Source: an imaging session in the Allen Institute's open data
# A visual cortex that gratings turn down, and a thin band of cells that runs against it

A moving pattern ought to make visual cortex more active. In this mouse it often did the reverse. While the animal sat still, the cells imaged in primary visual cortex were on average busiest in front of a plain grey screen, and the stronger or faster a grating was, the quieter they became. Running turned the effect of slow gratings into net excitation, but fast gratings suppressed the population in either state.

One small group of neurons went the other way. They were only weakly active on grey, responded best to the fastest motion, and lay mostly in two neighbouring planes, 207 and 247 µm deep. Cells at 207 µm were also among the first to respond to a grating, and on average they led a 4–5 Hz rhythm that gratings set off when the mouse had been resting for a while.

## The circuit and the experiment

Primary visual cortex (V1) receives signals from the eye by way of the thalamus. They arrive mainly in layer 4 and deep layer 3 and pass upward to layer 2. Layer 1, at the surface, holds a few inhibitory neurons among fibres from distant areas. Every input recruits inhibition as well as excitation, so a stimulus can lower a neuron's firing as well as raise it.

The mouse, a male of five and a half months, carried the sensitive calcium indicator jGCaMP8s, targeted to the cell bodies of neurons of all classes. Most recorded cells should therefore be excitatory, with an unidentified inhibitory minority. The 1,617 cells described here lay in eight planes, from 36 to 326 µm deep, within one column 400 µm wide. Each was sampled about 11 times a second for an hour. Activity is given as ΔF/F, the percentage change in fluorescence from a cell's own slowly moving baseline. Zero means that baseline, which need not be silence.

The session belongs to a learning study, but involved no task or reward. Gratings drifted in one of eight directions for two seconds, with one second of grey between them. Two blocks varied contrast from 5 to 80%. Two varied drift rate from 1 to 15 cycles per second (Hz), or 25 to 375 degrees per second. Occasional blank trials stayed grey, as did a six-minute interval midway. Of 1,120 trials, the mouse ran through 549, typically at 29 cm/s, and sat still through 474. The logged grating times were one second late, as the cells' direction-specific responses showed; times here run from the true onset.

## 1. Running reverses the net effect of a slow grating

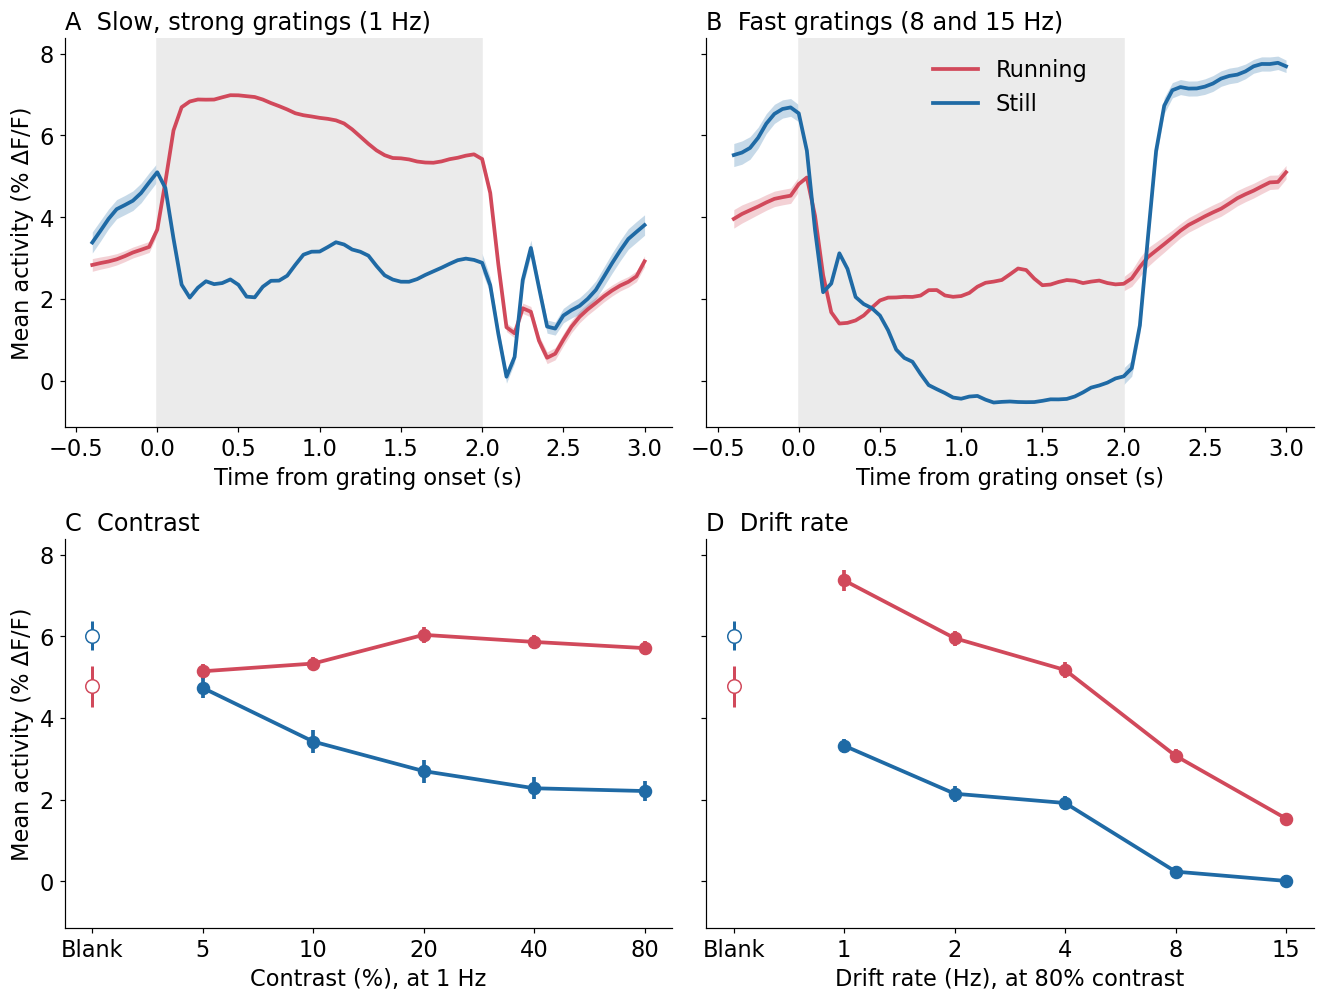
Slow gratings of 40–80% contrast moved the population in opposite directions in the two states (panel A; shading marks the grating). In the running mouse they held mean activity at 6.1%, against 4.8% on blank trials. In the still mouse they held it at 2.7%, against 6.0% on blanks. At rest, more contrast meant less activity: 4.7% at the faintest contrast and 2.2% at the strongest (panel C).

Compared with the moment before the grating, and averaged over directions, 66% of cells rose and 12% fell during running. At rest, 15% rose and 40% fell. Running by itself added little to the mean. During the long grey interval, activity was 4.2% while running and 4.1% while still. These values lie below the blanks because the baseline crept up during that interval.

The suppression came mainly from deeper cells. At rest, slow gratings cut activity at 247–285 µm from 9.6% to 2.6%, and halved it at 129–207 µm. At 88 µm they left it unchanged (3.1% on blanks, 3.2% on gratings). Net excitation during running was strongest at 88–207 µm, so the sign flipped most clearly at middle depths.

The gap between states appeared in all four blocks, so slow drift does not explain it. The reversal was present in uncorrected fluorescence, and also after removing all of the background glow from the tissue around each cell. There was one exception. In the 14 such still trials of the first block, activity rose at grating onset, though it stayed well below the running level. Blank trials were also few, 10 still and 12 running.

One candidate mechanism is surround suppression, in which a large pattern recruits inhibition from a wide area of cortex. Other work shows that it grows with contrast and weakens during locomotion (Ayaz and colleagues, 2013), but grating size was not varied here. The surprise is the reach of the effect. An earlier imaging survey found suppression below the grey-screen level to be rare outside one inhibitory class, the VIP cells (Millman and colleagues, 2020). A guess is that this sensitive indicator reveals steady background firing, and hence its loss, that older indicators missed.

## 2. Each cell keeps its preference, but running lifts it unevenly across depth

A quieter population was not a blind one. In 58% of cells, direction preferences from one half of the session predicted single-trial responses in the other half (correlation above 0.3). At rest these cells reached 12% for their preferred direction and fell below 1% for gratings at right angles to it, on either side of a grey-screen level of about 6%. A grating thus excited the cells that matched it and pushed the others down.

Running raised the preferred response to 22% and the right-angle response to about 3%. The difference between the two grew 1.7-fold, while preferred orientation shifted by a median of only 6 degrees. The population identified the direction of clear, slow gratings on virtually every held-out trial in both states. Running mattered for faint gratings of 5–10% contrast, where accuracy rose from 86% to 96% (chance is 12.5%).

Across all gratings, running raised activity in 74% of cells and lowered it in 8%. At 247–326 µm it raised 84–91% and lowered at most 4%. At 88 µm, near the top of layer 2, it raised only 53% and lowered 21%. The effect resembled a switch, since mean activity was no higher above 35 cm/s (5.7%) than at 5–15 cm/s (6.2%).

On grey, running raised about a fifth of cells and lowered a quarter, and the changes cancelled. They partly predicted each cell's response to running during gratings (correlation 0.3–0.5). Running therefore seems both to shift individual cells and to change how they weigh visual excitation against inhibition. This fits the finding that locomotion's effects on V1 interneurons depend on the stimulus (Dipoppa and colleagues, 2018).

## 3. Fast motion suppresses most cells, and they spring back when it ends

Gratings at 8 and 15 Hz pushed activity well below the grey level (panels B and D above). In the still mouse, 83% of cells fell below their pre-grating level, and mean activity sank to 0.1%. The population fell on 97% of these trials. Running only softened the fall, to 2.2%. Overall, 81% of cells were less active during fast gratings than during slow ones, or 59% with all background glow removed.

What followed a grating depended on its speed. When a fast grating vanished in front of the still mouse, activity leapt from about zero to 7% within 0.3 seconds, slightly overshooting the blank level. During running it recovered gradually. When a strong slow grating vanished, activity instead dropped within 150 ms in both states, bounced briefly at 300 ms and dipped again. The same grey screen thus met a population at 7.3% after fast motion and at 2.5% after slow motion, in the resting animal.

A plausible account is that fast gratings drive inhibitory neurons well and most excitatory neurons poorly. The cells would then be held down while remaining ready to fire, and released at the end. Slow gratings would leave them adapted. A withdrawal of steady thalamic input could produce similar suppression, and calcium signals cannot separate the two.

## 4. A thin band of cells prefers the motion that suppresses the rest

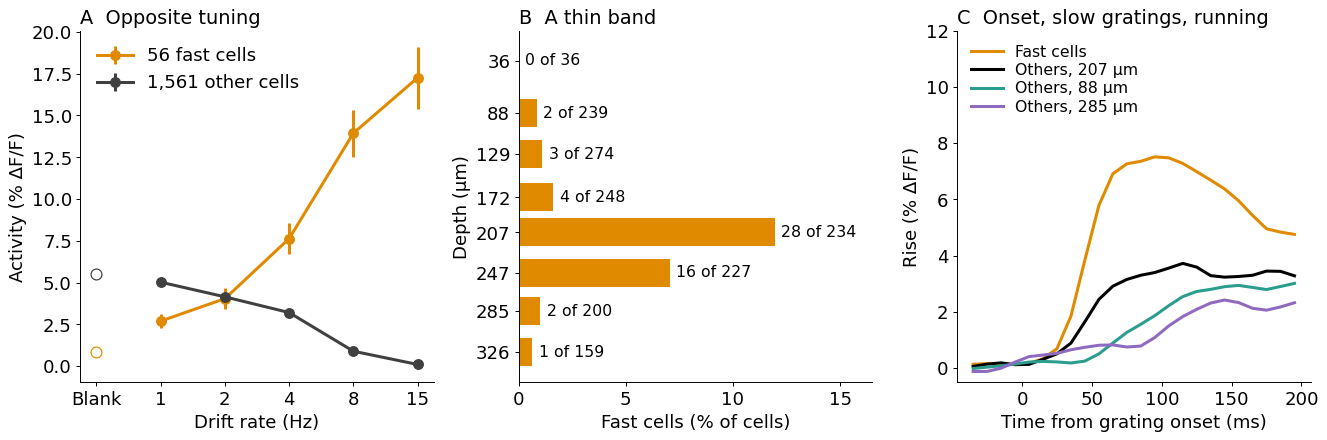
Fifty-six cells, 3.5% of the total, were driven above the blank level by fast gratings and preferred them to slow ones, with or without removal of background glow. These fast cells averaged 0.9% on blanks, 2.7% at 1 Hz and 17% at 15 Hz (panel A). Thirty-nine responded best at the highest rate tested, so their true optimum may be faster still. Their signal kept growing through the two seconds, and running raised it from 12% to 21%.

Their depth was sharply restricted (panel B). They made up 12% of cells at 207 µm and 7% at 247 µm, but 1% elsewhere. The plane at 172 µm, only 35 µm above the richest one and imaged simultaneously with it, held just 1.6%. Within the band they were scattered among ordinary cells, without detectable clustering. A second, fainter group may lie at 326 µm, where 5–12% of cells qualified once glow was removed, with a preference about a fifth as large.

The fast cells' preference was stable. Of 49 cells picked out from the first drift-rate block alone, 47 again preferred fast motion half an hour later. They brightened while the surrounding tissue on average was dimming. A few lay one above the other, but counting each such pair once would leave the band intact.

Could these be the inhibitory cells that suppress everyone else? Two observations weigh against that, though neither is decisive. They were usually selective for orientation, and only six were broadly tuned in the way typical of fast-spiking interneurons. Also, trials on which they were especially active were not trials of deeper suppression (correlation −0.03 at rest, +0.33 during running), although shared swings in activity could hide such a link.

The band as a whole looks like a channel for rapid motion. The 56 fast cells identified the direction of a fast grating on 99% of held-out trials, but random sets of 56 of their neighbours at 207–247 µm reached 92%, against 58% for sets from other depths. A guess is that the fast cells are excitatory neurons, the strongest recipients of a fast class of thalamic fibres that ends in a narrow stratum.

## 5. Excitation appears early at 207 µm and climbs toward the surface

The fast cells responded early even to slow gratings (panel C above). During running their mean signal reached half its initial peak at about 45 ms, and their neighbours at 207 µm did so at 48 ms. The planes above followed in order: 61 ms at 172 µm, 75 ms at 129 µm, 83 ms at 88 µm and roughly 100 ms in layer 1. These are group averages over all directions. For cells seeing their preferred direction, 88 µm trailed 207 µm by less, 10–25 ms.

Below 207 µm the order was less tidy, and the times are uncertain by tens of milliseconds. Cells at 247 µm took about 70 ms and those at 285 µm about 100 ms. The deepest plane gave a very small response as early as the fast cells', at 44 ms.

Suppression came later than the first excitation. Fast gratings half-activated the fast cells by about 50 ms, whereas the initial fall in the other cells, at rest, was half developed at about 100 ms. Part of that lag is the time calcium takes to clear.

The upward sequence is what the textbook flow from the thalamic input layer predicts. It suggests that the band receives direct thalamic input. A depth of 207 µm would ordinarily be assigned to layer 2/3, but cell bodies here were already densely packed at 88 µm, so the band may lie near the top of layer 4. No anatomical marker confirms this.

## 6. At rest, gratings can make the whole column pulse

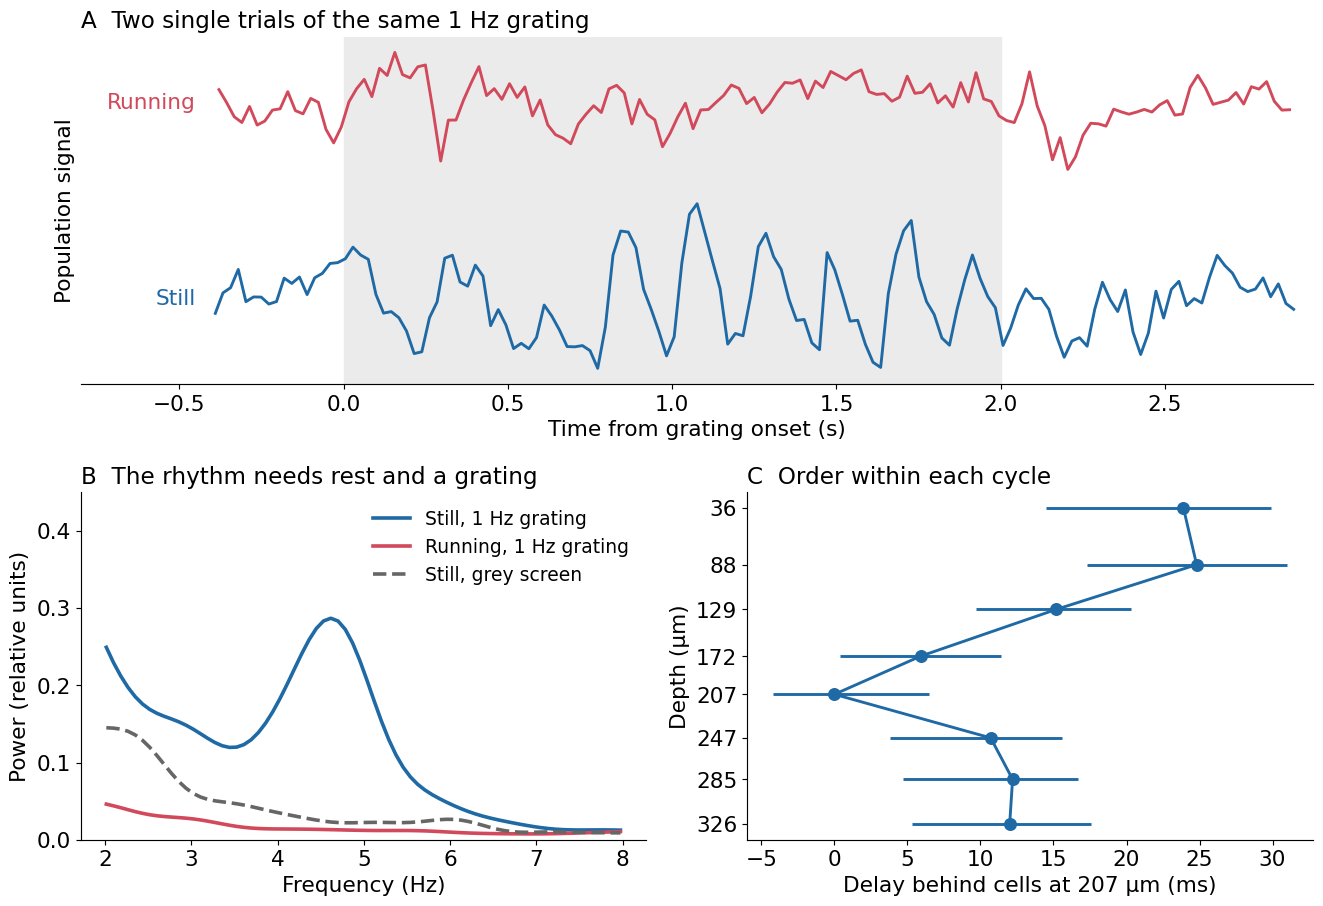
On many still trials the population broke into a rhythm large enough to see without averaging (panel A shows a strong example). Because the planes were scanned in turn, together they sample this shared signal 43 times a second. With gratings drifting at 1 Hz, the rhythm peaked at 4.6 Hz (panel B), so the brain was setting the pace.

A trial counts as rhythmic here if its 4–6 Hz power exceeded that of 99% of running trials. With 1 Hz gratings of at least 20% contrast, 37% of 176 still trials qualified. On the long grey screen, only one of 69 still stretches did, and no still blank trial did. The rhythm needed both rest and a stimulus. It also quickened modestly with drive, from about 3.6 Hz at 10% contrast to about 4.5 Hz at 40–80%.

Ninety-two percent of cells were locked to it, or 61% with all background glow removed, and virtually all rose and fell together. The average cycle had an internal order (panel C; bars span the middle half of cells). Cells at 207 µm peaked first, the deeper planes followed by 11–12 ms, and cells at 88 µm came 25 ms behind. The 207 µm plane came first on about half of rhythmic trials, and ahead of 88 µm on nine in ten.

Brain movement is an unlikely cause, because the wheel was motionless and movement should brighten some cells while dimming others. Stray screen light would have appeared during running too. Mean activity was lower on rhythmic trials than on other still trials (1.8% against 2.9%), yet the population identified grating direction on all 81 rhythmic trials tested.

Electrode recordings describe a 3–6 Hz rhythm in the V1 of immobile mice, resembling primate alpha waves. It is strongest in layer 4, where cells fire before those in the superficial layers (Senzai and colleagues, 2019), and it has been tied to the loop between thalamus and cortex (Nestvogel and McCormick, 2022). This may be the same rhythm, which would again suggest thalamic input near 207 µm. Yet in Senzai's mice it arose spontaneously and visual stimulation blocked it, the reverse of what happened here. Familiar stimuli can evoke 5 Hz oscillations (Gao and colleagues, 2021). Here the rhythm was rare in the first block's one long rest (6% of 32 still trials) and steady at 33–39% thereafter, but one session cannot separate familiarity from a mouse settling down.

## 7. The cortex switches quickly with movement and settles slowly into rest

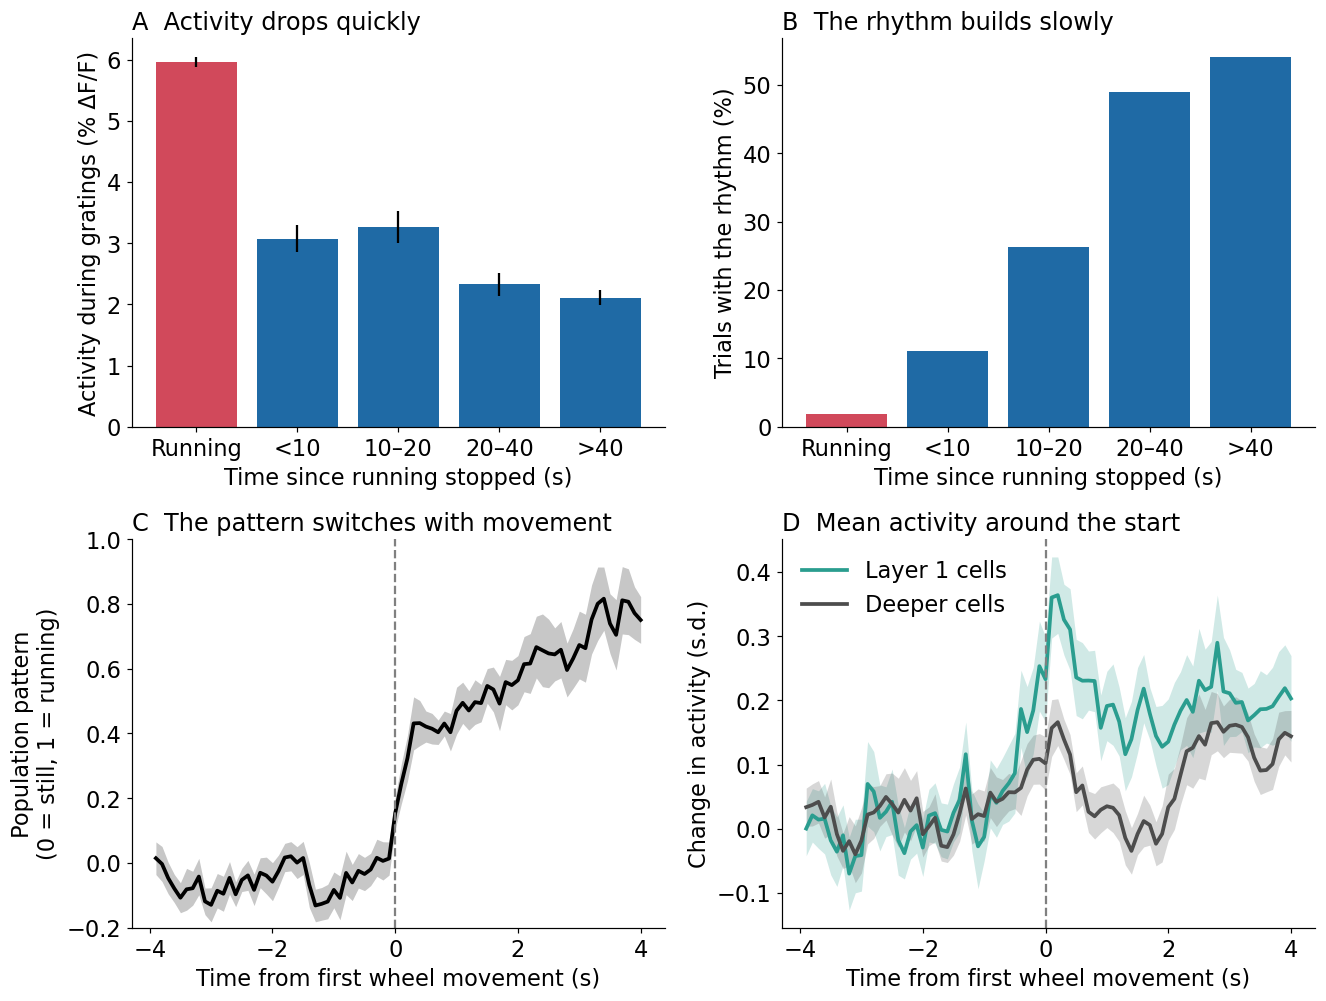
Stopping set off two changes with different time courses. Activity during clear gratings of 1–4 Hz halved within ten seconds, from 6.0% to 3.1%, and then eased down to 2.1% (panel A). The rhythm took much longer to develop (panel B). It appeared on 11% of trials in the first ten seconds, 26% in the next ten, and about half thereafter. Its power grew from early to late in all 12 rests that allowed the comparison. The weak responses of the resting cortex therefore do not require the rhythm, since most of the drop came first.

Starting gave little warning. Across 19 starts from rest, the pattern of activity that distinguishes running from stillness barely changed until the wheel first moved (panel C). It then covered about 40% of the distance to the running pattern within the first second, while the mouse was barely shuffling at about 2 cm/s. Brain movement could contribute to that first step.

Layer 1 cells gave a burst at the start, rising two to three times as much as the rest in the first second, relative to each cell's usual variability (panel D). The burst was not theirs alone: cells at 207–326 µm rose about two-thirds as much, while those at 88–129 µm hardly moved. Mean activity also crept up during the last second before movement, but this small, inconsistent rise is only a hint of preparation.

Acetylcholine is a candidate for the quick switch, because cholinergic fibres in V1 signal whether a mouse is moving more than how fast (Yogesh and Keller, 2024). The slow change could reflect fading arousal, which would let the thalamus slip into rhythmic bursting. Both assignments are guesses.

## What this session adds

In this column, a grating mostly redistributed activity that was already there. It raised the cells that matched it and lowered the others, and the balance depended on depth, the speed of the pattern and the state of the animal. Three different measurements pointed to 207 µm: the preference for fast motion, the early onset, and the lead within the resting rhythm.

All of this comes from one location in one mouse. Pupil size and eye position were unavailable, so arousal, gaze and eyelid narrowing cannot be separated from running itself. The most useful next test is whether the fast cells form the same thin band in other animals, and whether they share a molecular identity.

